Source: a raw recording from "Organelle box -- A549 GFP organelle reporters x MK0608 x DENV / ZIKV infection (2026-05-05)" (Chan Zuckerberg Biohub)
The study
Live human A549 lung adenocarcinoma cells carry one GFP organelle marker and one mCherry virus reporter. Wells combine MK-0608, an inhibitor of viral genome replication, or its solvent DMSO with no infection or with dengue (DENV) or Zika virus (ZIKV).

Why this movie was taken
It is one of 16 fields of well B2, the uninfected, DMSO-treated control; fields may overlap and are not independent replicates. Top left: GFP-SEC61B, marking endoplasmic reticulum (ER). Top right: label-free phase, one plane. Bottom left: mCherry pAL40, a DENV infection sensor; from general knowledge, such sensors are ER-anchored and move into the nucleus once cut by the viral protease. Bottom right: merge, GFP green, mCherry magenta. Spinning-disk confocal, 0.353 µm per pixel. Only 4 frames, at 0, 6, 12 and 18 h after the first, so cells can move, divide or detach unseen. GFP is a maximum projection that may miss part of the cells' depth. Fluorescence is reduced in size, with fixed contrast and gamma 0.7; the brightest parts can saturate. Bleaching, drift and focus are uncorrected. The field was not chosen for any event and may be uneventful.

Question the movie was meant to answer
Without virus or antiviral, what do the cells, their ER marker and the sensor look like over 18 h, and does anything change?

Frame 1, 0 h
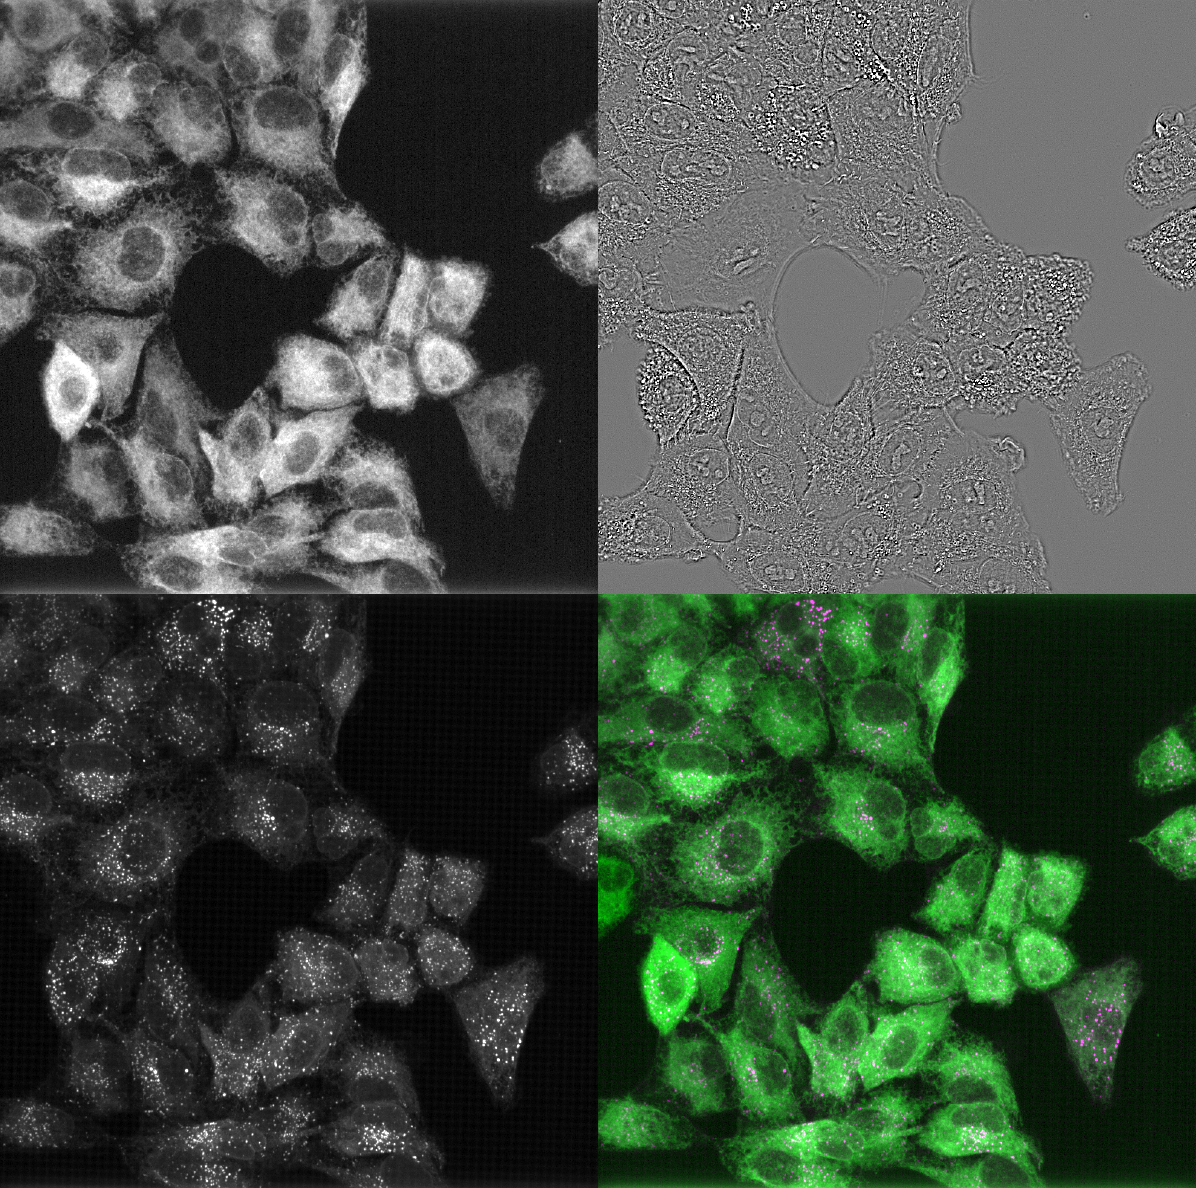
These A549 cells, an epithelial line from a lung tumour, are growing as a healthy-looking, incomplete sheet, and they set the baseline against which infected wells will be judged. SEC61B is a tail-anchored subunit of the ER's protein-translocation channel, so it traces the membrane where secretory proteins are made, and where flaviviruses would build their replication sites. Here the ER is dense beside the nucleus, often massed on one side of it, continuous with the nuclear envelope rim, and loosens into a lacy network in well-spread cells such as the one bordering the central gap. Compact cells in the neighbouring cluster look brighter, probably because they are thicker in projection, though expression also varies: the triangular cell at the outer edge, touching the cluster only at its corner, has little SEC61B.

The sensor gives a faint ER-like haze and nuclear rim. Most nuclei have only about half the haze of the dense ER beside them, close to the ratio SEC61B itself shows, as expected if no viral protease has cut the sensor. One cell at the field's margin has ordinary SEC61B but no sensor haze and no bright puncta, so it could not report infection, and it suggests that the puncta elsewhere come from the sensor rather than from autofluorescence. These puncta, mostly perinuclear, are not matched by SEC61B. They are probably mCherry persisting in lysosomes, where it resists acid quenching [PMC3931630], but aggregates are possible.

Phase shows mostly flat cells with distinct nucleoli and granular cytoplasm, with no obvious mitosis or widespread rounding. Open space leaves room to spread and divide, so the coming frames test whether organelle layout and sensor exclusion hold as the culture grows.

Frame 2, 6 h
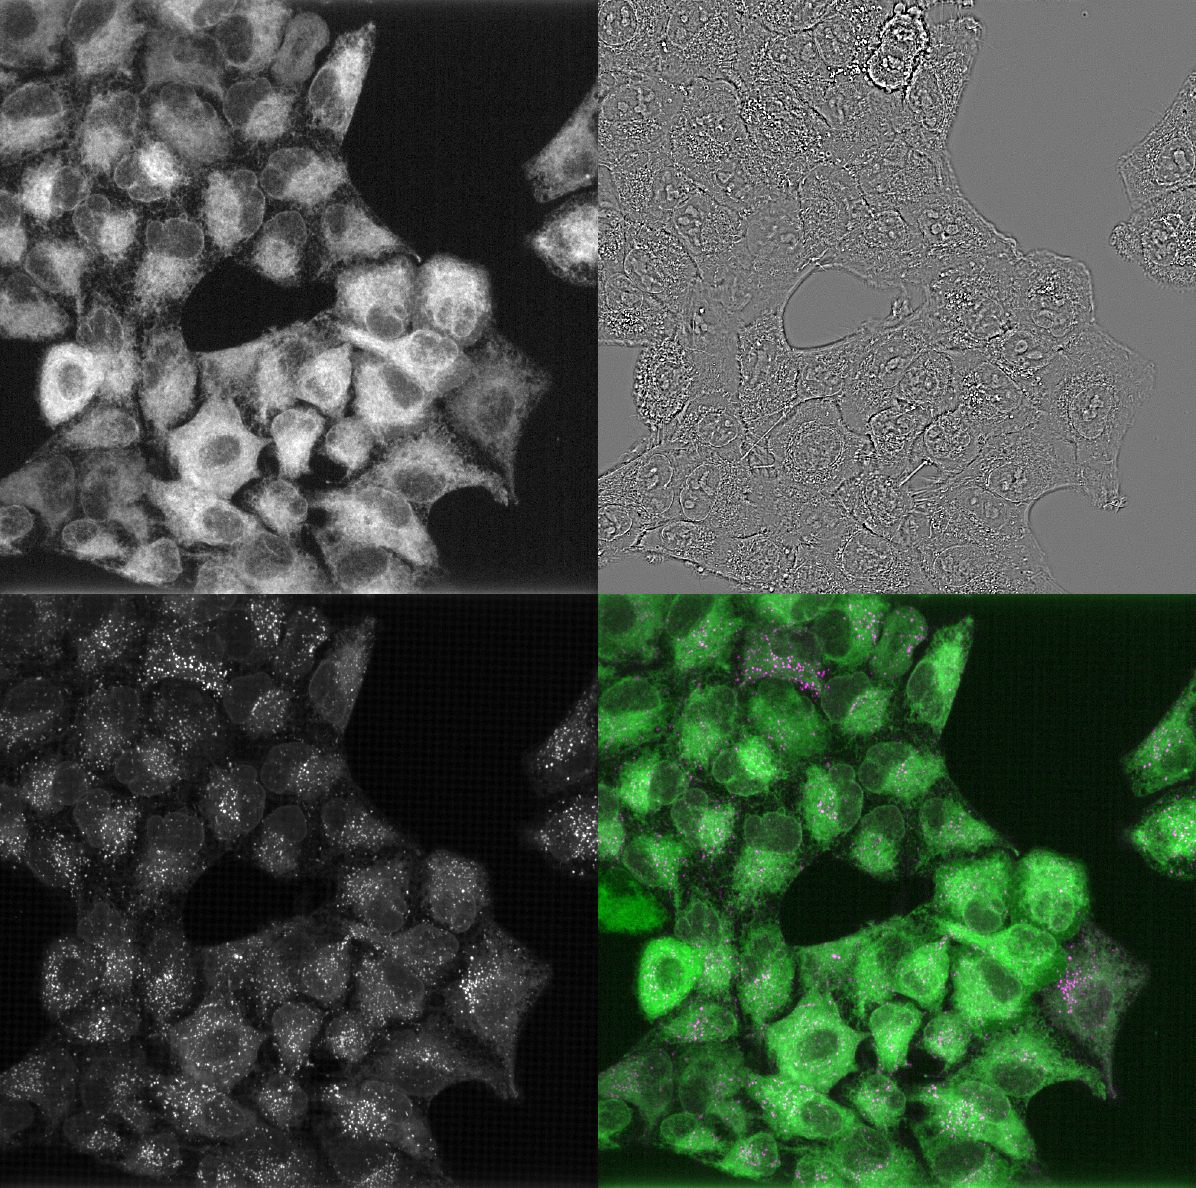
The uninfected sheet is spreading and filling in, with no sign that the ER or the sensor is under stress, and one cell is probably dividing. Cells have advanced into the central gap, whose bare area in phase has shrunk by roughly 60%, to about 500 square µm. The void in SEC61B is about twice that size, so thin lamellae with little dense ER are leading. The low-SEC61B triangular cell, which met the cluster only at a corner, now abuts it along a broad side and has flattened, its sensor puncta gathered beside the nucleus. More, smaller cells occupy the field, including compact neighbours below the gap, which probably reflects divisions missed between frames, plus migration.

Near the upper margin a phase-bright-edged cell is pinched at its waist into two lobes. It has lost its nuclear rim, and SEC61B is spread evenly around a small dim centre. Mitotic cells break down the nuclear envelope and keep ER out of the spindle region [PMC9066052], so a late stage of division is the best reading. It also has small surface blebs, so a dying or detaching cell cannot be excluded from one time point.

In the upper sheet, ER still masses on one side of many off-centre nuclei, with a sparse lacy network beyond, and many of these nuclei are indented or plainly lobed. Crowding or recent division may contribute. Nuclear rims remain clear in the other cells, and the sensor stays largely out of nuclei, consistent with no cleavage.

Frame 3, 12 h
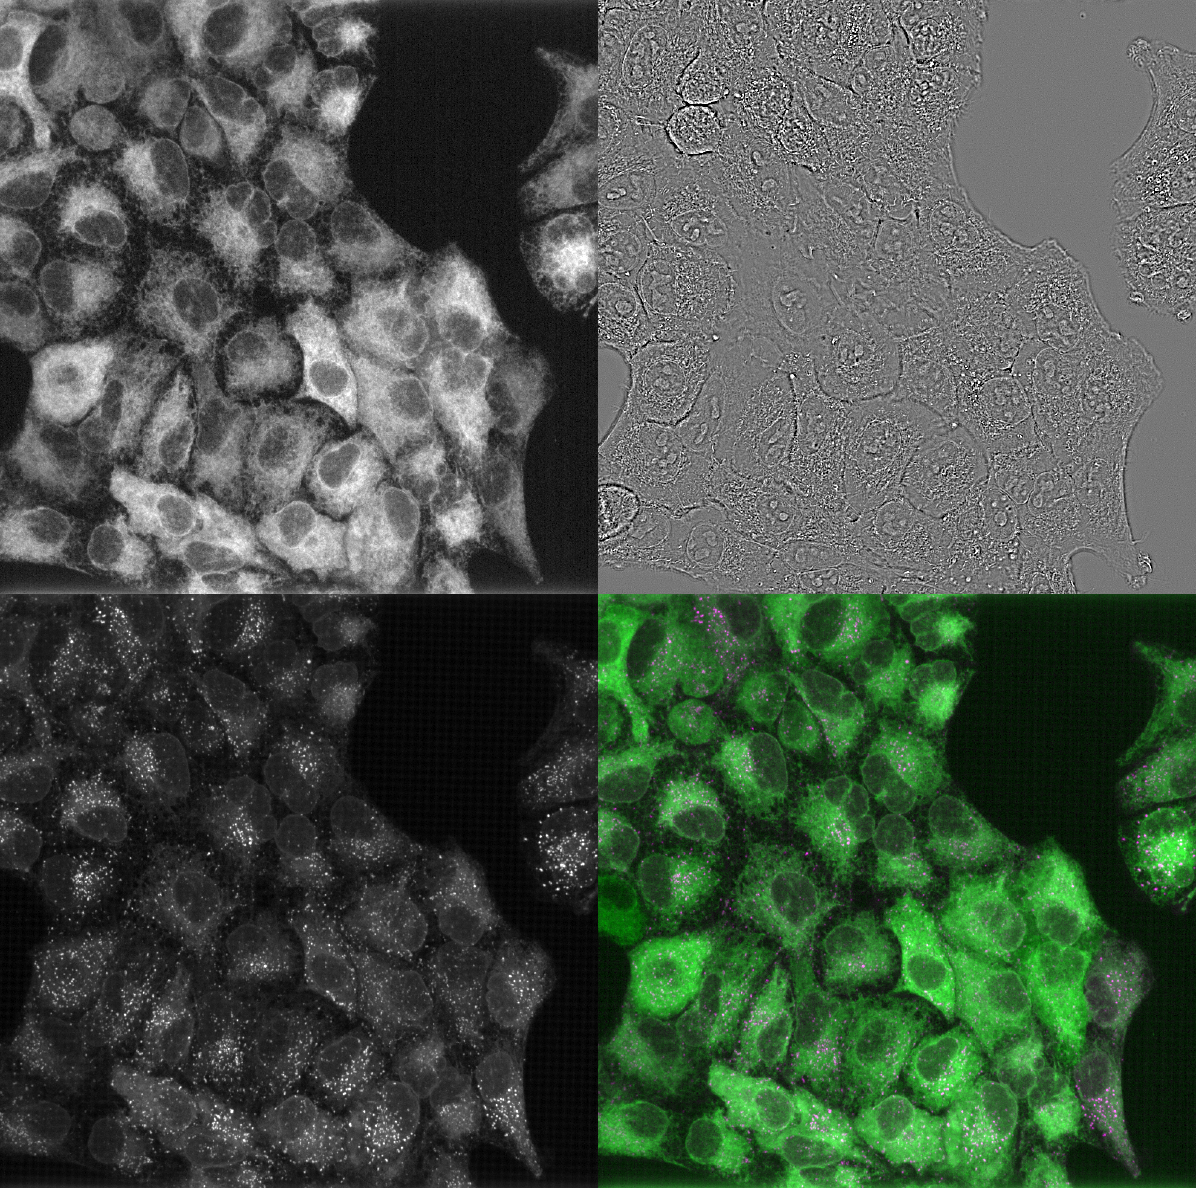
The uninfected sheet has sealed its central gap, with ER and sensor layout still normal. In phase, continuous cytoplasm now fills the former hole, occupied by flat cells whose SEC61B network opens into a lace toward their edges. Spreading and crawling from the margins probably closed it, with ER following the lamellae outward. The compact neighbours on its right side have also broadened, and their brightest ER has dimmed slightly, as expected when cells thin in projection, though bleaching could contribute.

Division probably continues. In the upper sheet two rounded cells abut along a straight, phase-bright boundary. Their SEC61B forms nearly even discs without the usual dark, rimmed nucleus, and the sensor does not outline one either. They may be sisters late in division, although two separately rounding neighbours would look alike. Where one low-SEC61B cell sat at the outer edge, two adjacent cells now share its weak SEC61B and sensor puncta, one stretched into a tail. They too are probably daughters of an unseen division, inheriting both traits. The pinched, phase-bright cell from 6 h is no longer recognisable, so its products or fate remain unresolved. Another round, phase-bright cell at the field's margin overlies a flat neighbour with normal ER and adds no SEC61B of its own there, so it may be loosely attached above the imaged planes, or dead.

Several nuclei remain deeply lobed or appear as clustered lobes. Irregular nuclei are common in A549, but imperfect chromosome segregation is possible. In flat cells the sensor still outlines nuclear rims without filling nuclei, so there is no sign of cleavage.

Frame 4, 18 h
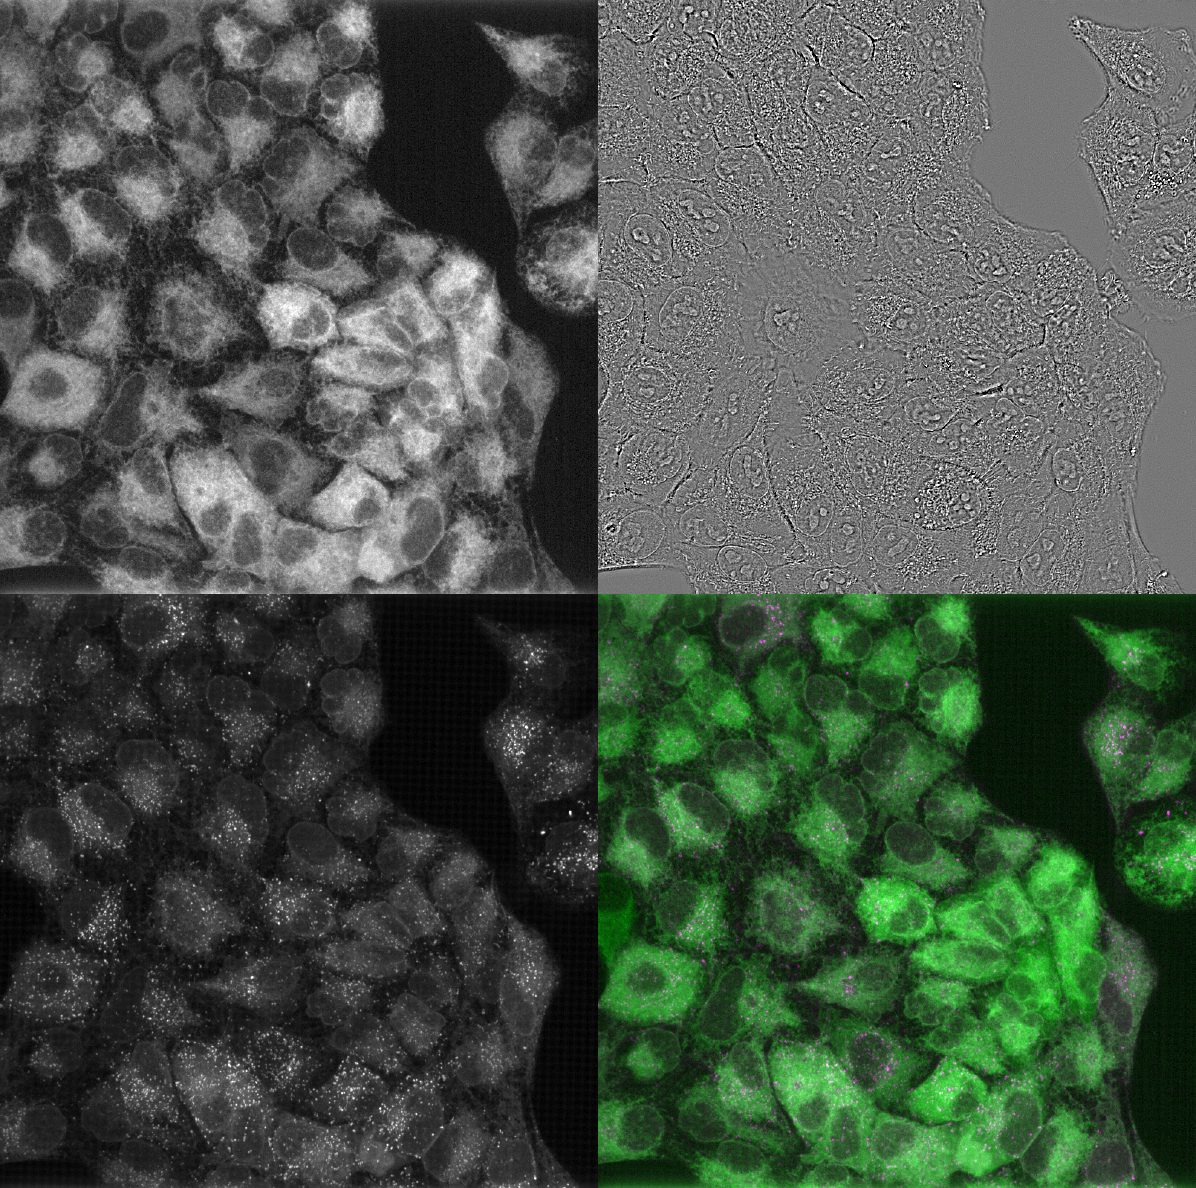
The uninfected culture is becoming more crowded, and cells that were broad are packing together again. Near the outer edge, where a few wide cells lay at 12 h, several narrower cells now crowd side by side, some with closely paired, elongated nuclei. Unseen divisions plus inward movement of neighbours would explain this. Their brightest ER has recovered only slightly, and SEC61B per cell area across the field is a little lower than at 12 h, so thinning and spreading probably explain much of the earlier dimming, but some bleaching cannot be excluded. The rounded pair of 12 h is gone. Flat cells with rimmed nuclei lie there instead, which would fit sisters that finished dividing and spread. In phase, the separate island and the sheet now touch through a small ruffled bridge with little ER, splitting the open space in two. The closed gap stays covered by flat cells with lacy ER.

Lobed nuclei persist, and one large lower cell appears binucleate, although overlapping neighbours could look similar. A nearby compact cell is packed with phase-bright vesicles; lipid droplets or other storage organelles, or early stress, are possible, but its ER remains bright.

The sensor still marks nuclear rims and perinuclear puncta without filling nuclei, and its nuclear level is no higher than at the start. The puncta have become finer and dimmer while the diffuse haze has not, so the older sensor in them is probably turning over, being diluted or bleaching. The marginal cell that lacked the sensor at 0 h still has none. Over 18 h, growth and movement reshape cells and ER, but nothing suggests protease cleavage, giving infected wells a dynamic baseline with sensor exclusion intact.

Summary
A549 cells keep a continuous ER that includes the nuclear envelope, is dense beside the nucleus and spreads as a lace into thin cytoplasm. SEC61B marks this membrane, and its layout followed cell shape as the uninfected sheet grew from covering about 70% of the field to about 90%. At 0 h the sheet enclosed a large gap. By 6 h its bare area was roughly 60% smaller, with thin lamellae ahead of the dense ER, and by 12 h flat cells with lacy ER covered it; spreading and crawling probably closed it. A cell pinched into two lobes at 6 h, without a nuclear rim, was probably dividing, and an abutting rounded pair at 12 h may have been late in division. A low-SEC61B cell that touched the sheet by a corner at 0 h had flattened against it by 6 h. Two similar cells lay there at 12 h, probably its daughters. By 18 h narrow cells packed the outer region, and the separate island had touched the sheet. The sensor kept a faint ER haze, nuclear rims and perinuclear puncta in nearly all cells, as expected without viral protease.

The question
The movie answers this largely for its own field. All four frames show a living, largely adherent culture with intact ER. Sensor haze in flat-cell nuclei stays at about half to two-thirds of that in the dense ER beside them, much as for SEC61B, and does not rise, so nothing suggests cleavage. What changes is cell arrangement: the gap shrinks at 6 h and is closed at 12 h, and crowding is clear at 18 h. The sensor also changes: the puncta's total signal per cell area falls by nearly half over 18 h while the haze does not fall. Other uninfected fields, with or without MK-0608, show the same decline, so it belongs to the baseline. Turnover, dilution by growth, or bleaching of old protein while new sensor refills the ER could each cause it. Six-hour intervals hide most divisions and deaths, and neighbouring fields are not independent. Without infected wells, it cannot show that the sensor would respond. A related ER-anchored reporter moved into nuclei from about 8 h after dengue infection in other cells [PMC9640912], so 18 h should be long enough to see it.

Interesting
1. Sensor and SEC61B levels vary independently between cells. One cell at the field's margin has ordinary SEC61B but no sensor haze or bright puncta in any frame, so it would look uninfected whatever happened to it. The low-SEC61B cells at the outer edge instead have strong sensor haze and many puncta, and two neighbours share this by 12 h, so the trait may be inherited. In another field of this well a cell without haze did carry puncta that faded, perhaps leftover sensor. Confidence is high for the sensor-free cell, moderate for inheritance and for puncta coming from the sensor; lineage tracking, per-cell intensities and LAMP1 labelling would test these.

2. Many nuclei are lobed or clustered, a few at 0 h and many from 6 h, and one large cell looks binucleate at 18 h. Missegregation or failed cytokinesis is possible, but A549 nuclei are often irregular and cells overlap. Confidence is high for the shapes, low for the cause; a DNA label and z-stacks through mitosis would tell.

3. In every frame, ER gathers on one side of many off-centre nuclei, often where the puncta lie. This may reflect centrosome-based organisation of ER and lysosomes. Confidence is moderate; centrosome and LAMP1 labelling, with nocodazole, would test it.

